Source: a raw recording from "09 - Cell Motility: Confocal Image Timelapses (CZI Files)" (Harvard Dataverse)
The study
Live cells with a constitutive red reporter were imaged hourly in hydrogels (3D culture inferred). Species, cell type and gel composition are not stated. Conditions are Control, Stiff (inferred: gel stiffening) and CondMed (inferred: conditioned medium), each with three gels and three fields per gel, in four sessions.

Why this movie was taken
It is one of many recordings collected for cell tracking and motility; this is CondMed, gel 3, field 3. Left (grey): red reporter, maximum projection of 27 confocal planes (nominal step 5.67 µm). Right: the same signal in red over brightfield (middle plane only), used to track gel drift. Both panels show one 639 µm field. Ten frames, 1 h apart, labelled hours 65-74 (file clocks suggest up to 1 h earlier); what hour 0 marks and treatment timing and dose are unknown. Drift in xy and focus is uncorrected: shared motion is gel or stage drift, and cells can brighten or fade by changing depth. The brightest parts saturate. Lack of red does not mean lack of reporter. Large round outlines are unidentified.

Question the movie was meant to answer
Do individual cells move or change shape over these 9 h, beyond any motion shared by the whole field?

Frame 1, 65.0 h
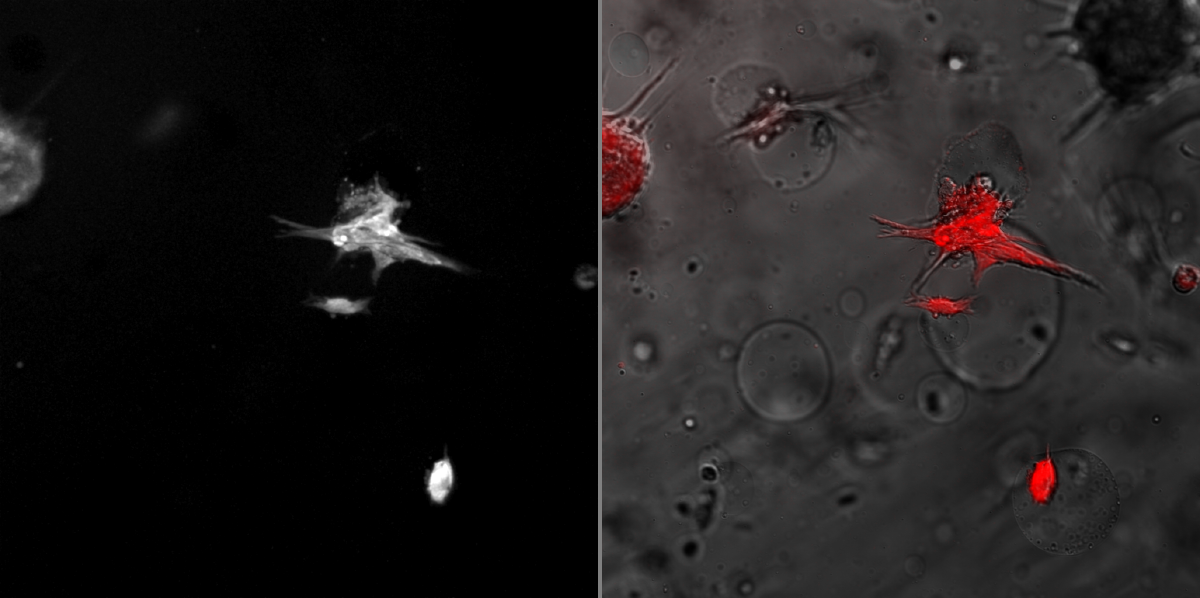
These are living cells embedded in a hydrogel, where a cell moves by pushing out actin-driven protrusions, gripping the matrix and pulling its body forward with actomyosin contraction. In other 3D gels, a dense mesh also has to be squeezed through or digested, so cells often extend and retract processes for hours with little net travel. Conditioned medium (inferred here) would expose the cells to factors secreted by other cells, which could alter this behaviour; hourly imaging tests whether they move or reshape independently of the gel.

At 65 h the cells are already in several states. The central body is strongly spread, with tapered arms reaching in opposite directions and streaks running along them, which suggests tension along its length; it may be several cells packed together. Just beside it a small spindle cell has short pointed ends, while a more distant cell is compact with one thin process, apparently against a round outline. The large rounded masses at the field edges, probably multicellular clusters, send straight spikes into the gel, as invading or anchoring cells do. One of them shows almost no reporter, perhaps because of depth or low expression. A single frame cannot show which protrusions are advancing.

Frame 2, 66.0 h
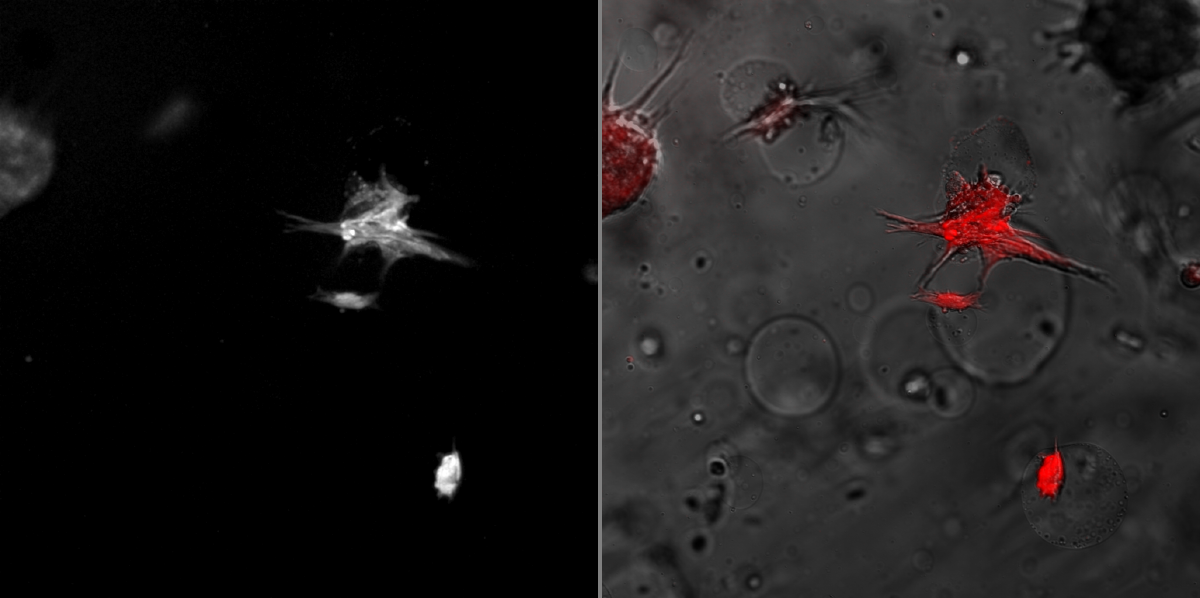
A small unlabelled cell inside the round outlines near the central body moves on its own, while the large cells only remodel their edges. It was long and ragged at 65 h; it is now a round, refractile body roughly 55 µm away, beside a smaller outline, after the field's shared drift of about 10 µm is allowed for. Nothing is left at its old position and no second candidate is nearby, so this is probably one cell that let go, rounded up and travelled. Hourly sampling leaves some doubt about identity.

The central body, the spindle cell and the compact cell follow the drift exactly, as do the round outlines, so none of them migrates. The central body keeps its opposing arms at nearly the same reach, as expected if they are anchored and under steady tension. The compact cell keeps its thin process and puts out two short points at its other end, probably actin-based probes of the matrix.

The nearly reporter-free edge cluster loses its longest spike, about 60 µm, down to a stub. Its other spikes and a small particle beside the lost one remain visible, so retraction is plausible, although a tilt out of focus is not excluded. The small round cell at the far edge dims as drift carries it partly out of view, so its fading is not evidence of death.

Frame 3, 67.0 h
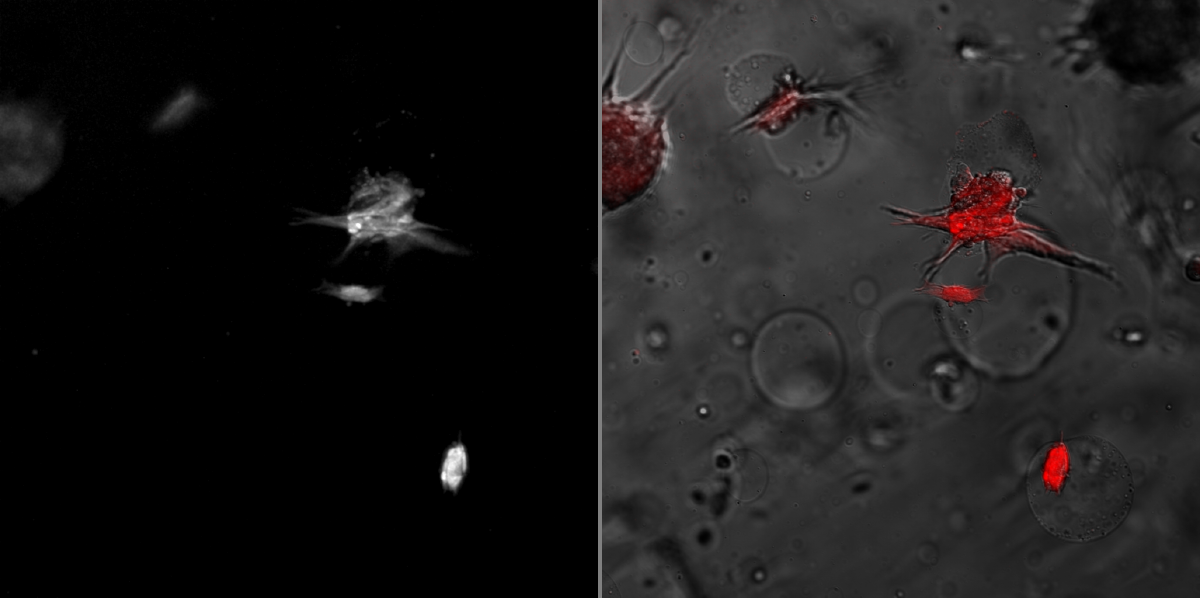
The small unlabelled cell keeps moving: its rounded body travels a further 25 µm or so relative to the gel and now lies over the rim of the smaller round outline, near the central body. A rounded cell that shifts this far in an hour probably holds the matrix only weakly, as in rounded, contractility-driven migration known from cancer cells (PMC13286362), though its type is unknown here.

The reporter-bright cells behave differently. The central body, the spindle cell and the compact cell again shift about 9 µm together with the outlines, so none of them moves through the gel. The central body's long arm fades in the reporter yet remains in brightfield at about the same reach. The dimmer edge cluster and the brighter elongated cell near it point to a depth shift, so I would not read this as retraction. The persistent arms fit stable adhesion to the gel. The central body's opposite margin looks blunter, perhaps because a short spike withdrew, though depth could contribute.

The compact cell becomes smoother-sided while keeping its thin process and the short points opposite. Its side projections were probably short-lived probes that failed to grip.

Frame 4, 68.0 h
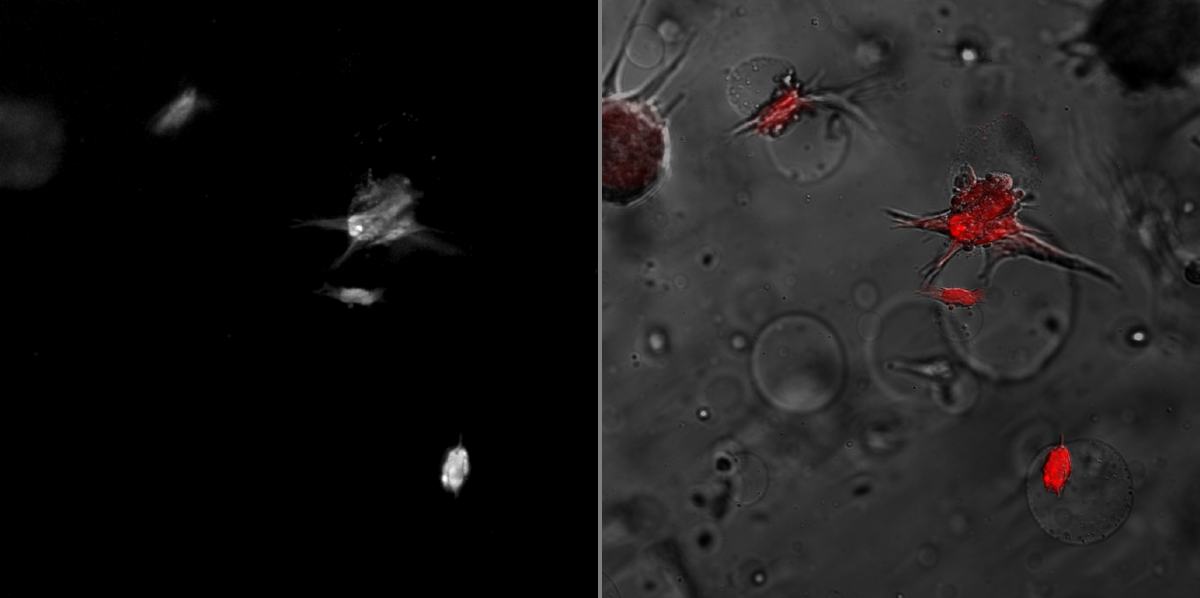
The small unlabelled cell spreads again: from a rounded body beside the smaller round outline it sends a long tapered process back across the larger outline, while its body shifts only about 10 µm. Rounding and spreading within a few hours implies fast turnover of its adhesions and actin. The cell near the field edge does the opposite, since its two-part, elongated form of the first hours is now a single round refractile body, with no net displacement.

The central body seems to redistribute its contents between fixed anchors. Its arms keep their reach in brightfield, while the streaks inside it, which ran mostly along the arm-to-arm axis, now slant more obliquely. If it contains several cells, they may be reorienting against one another; a different depth of the same body being imaged could also produce this. The arm toward the spindle cell is clearer in the reporter as the body dims, and the opposite margin shows a short beaded spike and rounded bumps, possibly small protrusions or blebs.

The long arm dims again without shortening, and the edge cluster fades as its elongated neighbour brightens, so a depth change still explains these better than retraction. Shared drift is now about 3 µm. The spindle and compact cells follow it, with no clear migration.

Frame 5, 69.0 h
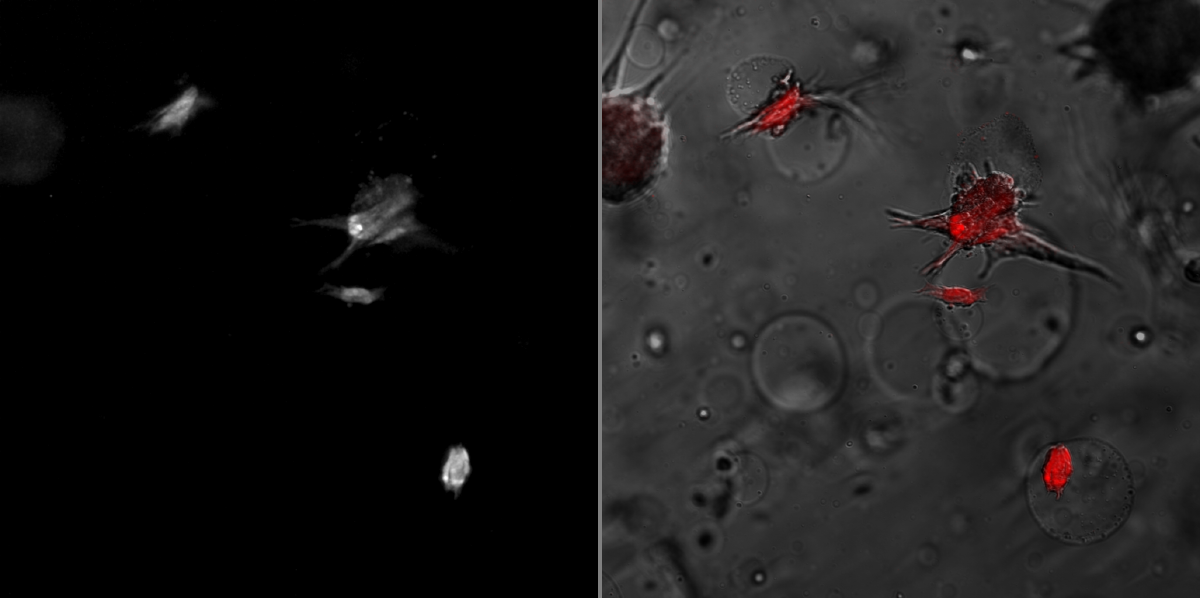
Two cells pull in processes this hour. The small unlabelled cell withdraws its long tapered process and becomes a round body again, about 20 µm further toward the end where its body already lay. The process probably lost its grip and was drawn in by cortical contraction as the body advanced. The compact cell loses the thin process it had kept since 65 h. That end is rounded in the reporter and no process shows in brightfield, while the body stays bright and in place, so its tip probably lost grip too, without the traction to move the body. Its short points at the other end remain.

The central body holds its two opposing arms, but reporter now reaches about 10 µm further along the arm toward the spindle cell. Brightfield shows little matching advance and the rest of the body dims, so that arm is probably coming into the imaged depth, although cytoplasm filling an existing process would look similar. On the opposite margin the beaded spike breaks up and short spikes replace some of the rounded bumps, suggesting turnover of small protrusions.

The elongated cell near the dimming edge cluster looks sharper and shows fine processes, probably revealed by the continuing depth shift. With almost no shared drift, none of the reporter-bright bodies migrates.

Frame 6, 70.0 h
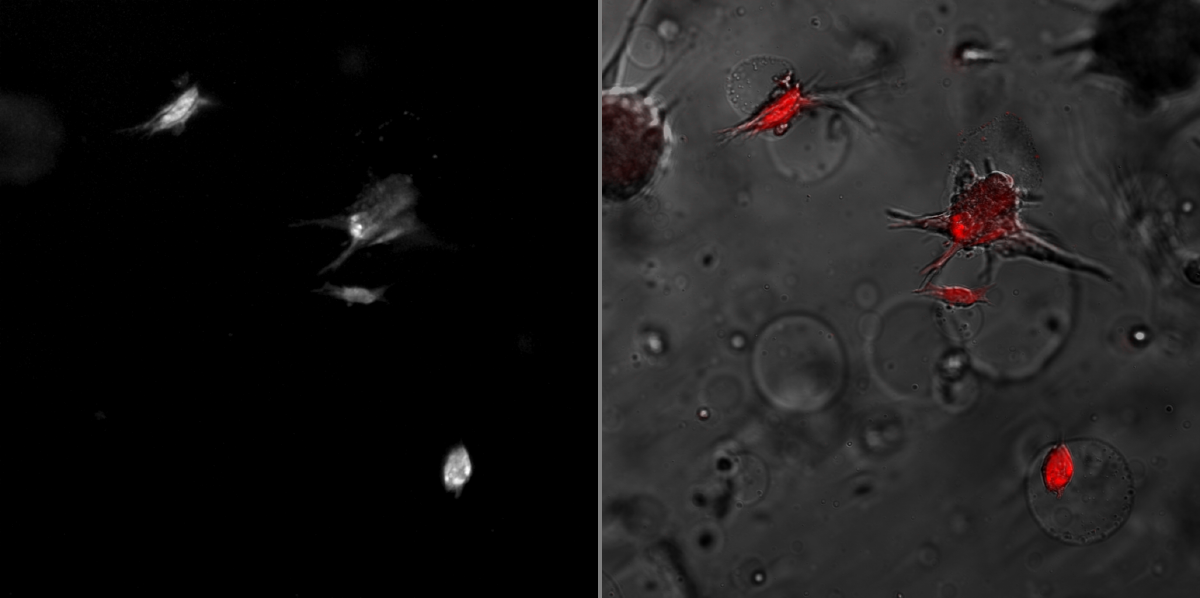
The cells rework their ends without moving their bodies, and with almost no shared drift this is easy to judge. Even the small unlabelled cell near the round outlines rests, staying round and shifting only about 3 µm, so its travel comes in bursts. A third small cell, beyond the central body, lengthens along one side with little displacement.

The elongated cell near the edge cluster becomes slimmer and more polarised. Its reporter-filled tail reaches about 15 µm further while the opposite end stays put. Brightfield shows much less gain and the cell also brightens, so part of this is probably a dim tail coming into the imaged depth. A faint reporter haze beside the field-edge cell fits that continuing shift.

The spindle cell's two tips both reach a few micrometres further while its centre holds. If real, that is stretching between opposing grips, which would balance traction and give no net travel.

The compact cell shows a short, faint process again at the end that had rounded off, in both the reporter and brightfield, and keeps its points at the other end, so both ends remain able to protrude. The central body keeps its arms at the same reach. Its brightest spots rearrange slightly near the arm bases, where depth and internal movement cannot be separated.

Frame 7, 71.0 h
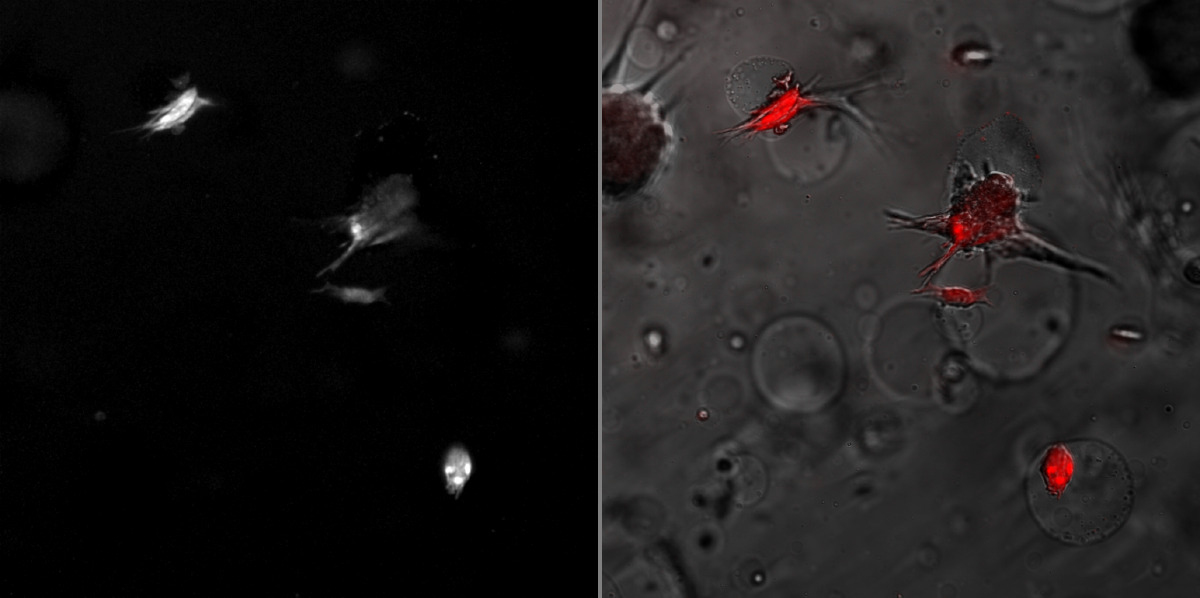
The nearly reporter-free edge cluster shows the largest change: its dark margin retreats roughly 40 µm toward the field edge and its spikes fade to faint blurs, while nearby cells hold their places. If the spikes lost grip, stored tension could have let the cluster recoil. However, no reporter traces it and brightfield shows one plane, so a local depth change could explain it.

The small cell near the field edge changes state too. Round for the past three hours, it elongates and shifts about 10 µm toward the central body while the gel stays still, which probably means it is spreading and starting to pull. The small cell near the round outlines stays put.

The elongated cell keeps its body in place and separates into clearer parallel strands, with a new fine side process and a tail slightly further out. This suggests continued probing along its existing axis, though sharper focus contributes.

The central body's outward-pointing arm fades in the reporter but remains in brightfield, so it has not retracted. The arm toward the spindle cell holds its reach and grows brighter, which fits a depth shift. The spindle cell's tips barely move, so last hour's stretching has not continued. The compact cell loses its short upper process again and its reporter gathers into patches, probably internal rearrangement; I see no division.

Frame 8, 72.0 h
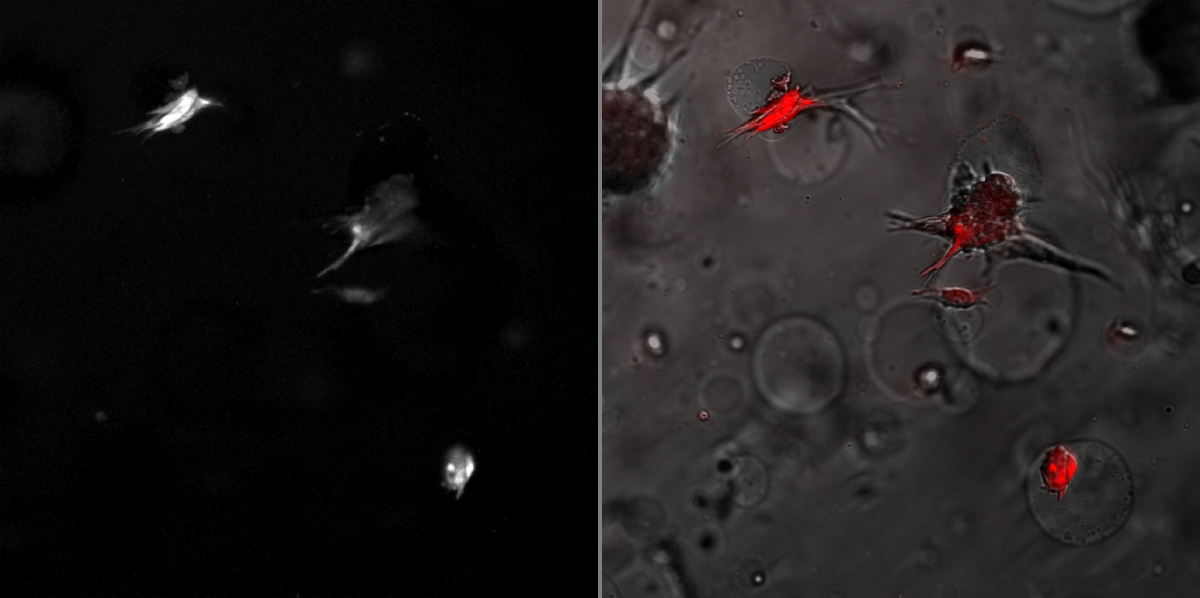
The small cell near the round outlines moves again after two quiet hours. Its rounded body slides off the smaller outline and shifts about 24 µm back into the larger one, against almost no shared drift. It now carries a faint reporter haze, so it is probably a reporter-expressing cell that was out of the imaged depth. Staying round while it moves suggests weak grip and cortical contraction more than pulling by long processes.

The compact cell reshapes its edge without travelling. It becomes broader and lopsided, with a ragged corner and a notch setting off the narrow point it has carried at that end since the early hours, and its bright patches shift. The body stays beside the round outline, so this is probably local protrusion and contraction without enough grip to pull it forward.

The central body keeps its anchors. Its arm toward the spindle cell appears as one bright, straight strand in the reporter, while brightfield reach is unchanged. The dimmer, blurrier spindle cell points to a depth change; bundling of strands under tension is a weaker possibility.

The dark edge cluster recovers none of its lost ground and retreats only a few micrometres more, so the cause of its change remains unclear.

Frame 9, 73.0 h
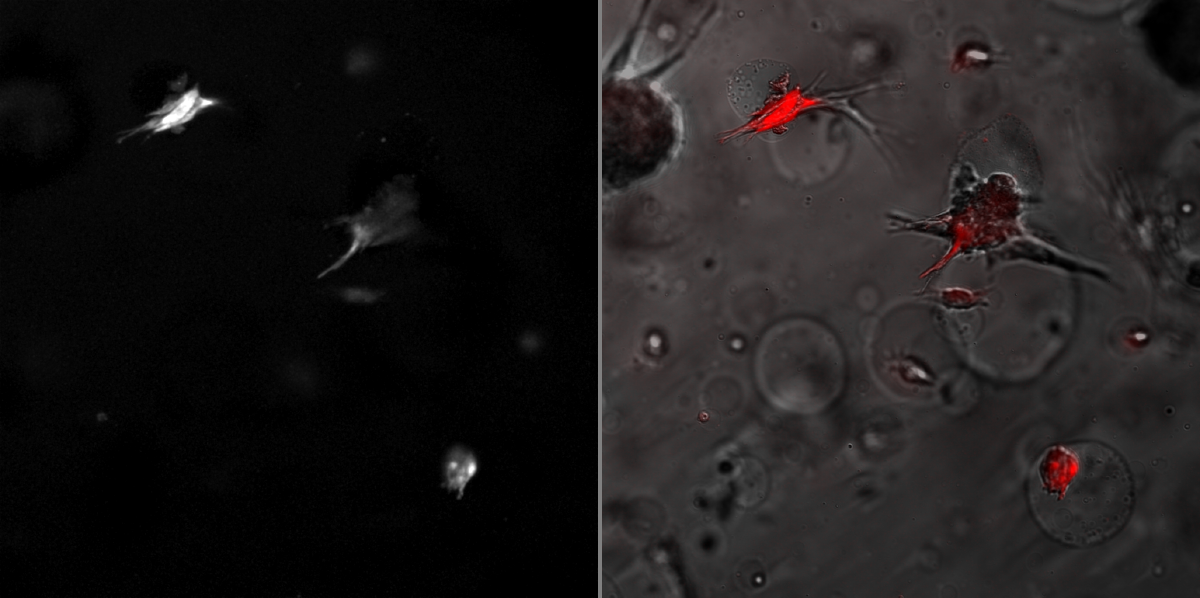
The small cell near the round outlines spreads out and moves further. From a round body it becomes tapered, with several short processes fanning from its broad end, and it shifts about 15 µm toward them, while the outlines hold still. Its reporter haze moves with it and grows stronger. The fan of processes probably forms its front, gripping the matrix so that contraction can pull the body along, a more adhesive mode than its rounded step an hour ago.

The cell near the field edge shifts about 13 µm the other way, away from the central body, returning to where it rested before 71 h. Opposite directions in a still field rule out drift as the explanation for both. Both cells are out of focus, so their exact outlines are uncertain.

The reporter-bearing edge cluster also shifts about 11 µm beyond the shared motion, in the direction its spikes point, and its upper and lower margins move together. Traction through the spikes could drag it, although a different cross-section in focus could imitate this.

The large spread cells remain anchored. The central body keeps its arms while its reporter dims, and the spindle cell dims too, so depth remains the likely cause. The compact cell keeps its ragged edge without travelling.

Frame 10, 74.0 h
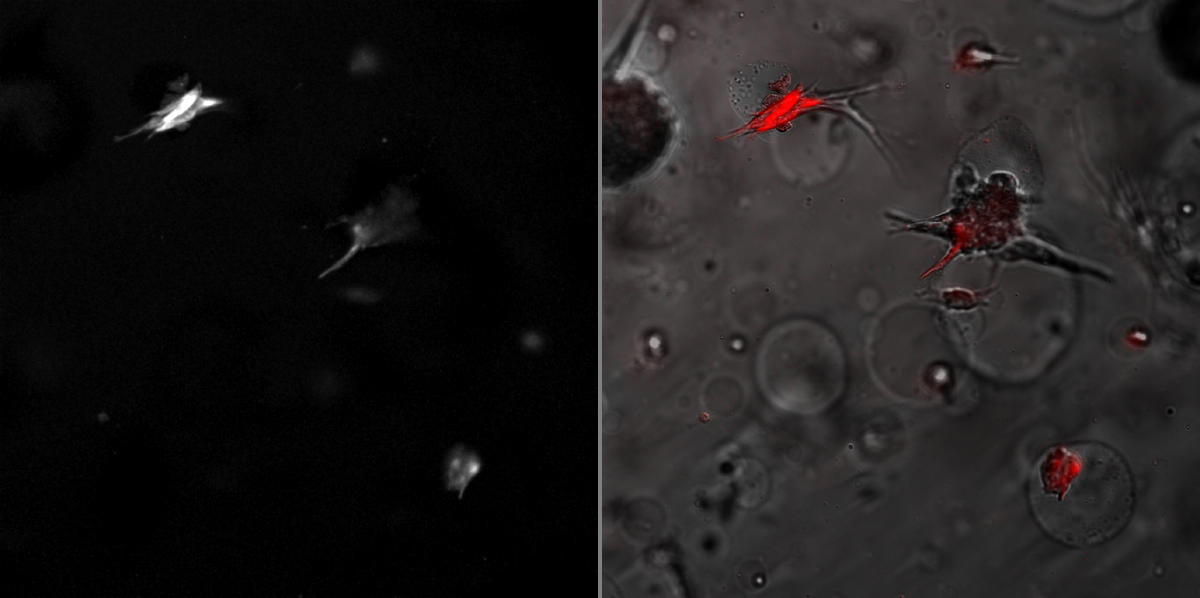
The small cell near the round outlines withdraws its fan of processes, rounds up, and shifts about 24 µm back the way it came. Its reporter haze moves with it while the outlines and larger cells hold still. It probably released its grips, and recoil or contraction carried the body back. This is its third switch from an extended to a round form, so it looks like repeated exploration rather than directed migration. A depth change could still contribute to the rounding.

The cell near the field edge now stays put, so its previous step was not sustained. The third small cell, beyond the central body, shows a longer, clearer process but shifts only about 4 µm.

The dark edge cluster's margin withdraws about another 15 µm, so its retreat continues. Depth remains as likely as recoil.

The central and elongated cells keep their anchors. The central body's arm toward the spindle cell stays bright while the rest of the body is now dim. The compact cell keeps its narrow projection while its reporter dims and its bright patches rearrange. Across these nine hours, the larger cells reshape without clear travel, while the small cell near the round outlines moves repeatedly through its surroundings.

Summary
These cells live in a hydrogel, where travel requires protrusion or squeezing, some grip and actomyosin force. Two behaviours appear side by side. The larger cells remodelled in place: once the shared drift (about 19 µm from 65 to 67 h, little afterwards) is removed, the central body, probably several cells, and the spindle and elongated cells stay put, and the central arms keep their brightfield reach through 74 h, consistent with stable adhesion. The compact cell lost its thin upper process at 69 h, showed a short one again at 70 h, and kept small points at its other end from 66 h while its body became broader and lopsided. By contrast, a small cell among the round outlines moved by about 55 µm in the first hour, if it is one cell, then in steps of roughly 10-27 µm separated by a rest from 69 to 71 h, alternating between extended (65, 68, 73 h) and rounded forms. The dark edge cluster lost a long spike at 66 h, and its margin withdrew about 40 µm at 71 h and further by 74 h. Reporter brightness is a poor guide to these changes. The central body, the spindle cell and one edge cluster faded while the elongated cell and one central arm brightened, which fits a slow depth shift better than bleaching.

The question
Yes, individual cells change shape and at least one moves beyond the shared motion. The small cell among the outlines gives the clearest movement, measured against outlines that hold still; its path from 66 to 74 h is over 100 µm but its net displacement then is only about 20 µm. A second small cell near the field edge moved about 10 µm at 71 h and returned at 73 h. The central, spindle, elongated and compact cells show shape change or steady anchorage without clear travel. Hourly sampling, focus changes and single-plane brightfield limit identity and depth tracking, most of all for the 65-66 h step. This one field cannot show whether conditioned medium causes any of this.

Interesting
The small cell repeatedly switches between round and extended forms and moves in both. In cancer cells, rounded migration relies on low adhesion and strong cortical contraction and can interconvert with elongated migration (PMC13286362); whether that applies here is a guess, since the cell type is unknown. I am fairly confident of the movement, less of the mechanism. Imaging every few minutes with labelled actin, with and without myosin or ROCK inhibition, would test it.

One arm of the central body brightens about sixfold on the display scale from 65 to 73 h while the body fades about threefold. The arm may simply lie at the depth the imaged volume is moving into, or belong to a separate cell. Depth is my first choice, with moderate confidence. Single-plane stacks with nuclear and membrane labels would separate these.

Both edge clusters move late on. The dark one withdraws as its spikes fade, while the other shifts roughly 10 µm along its spikes at 73 h. Lost grip on one side and traction on the other could explain this, but changes in focus are a strong alternative, so confidence is low. Brightfield stacks with embedded beads would show whether the gel deforms.

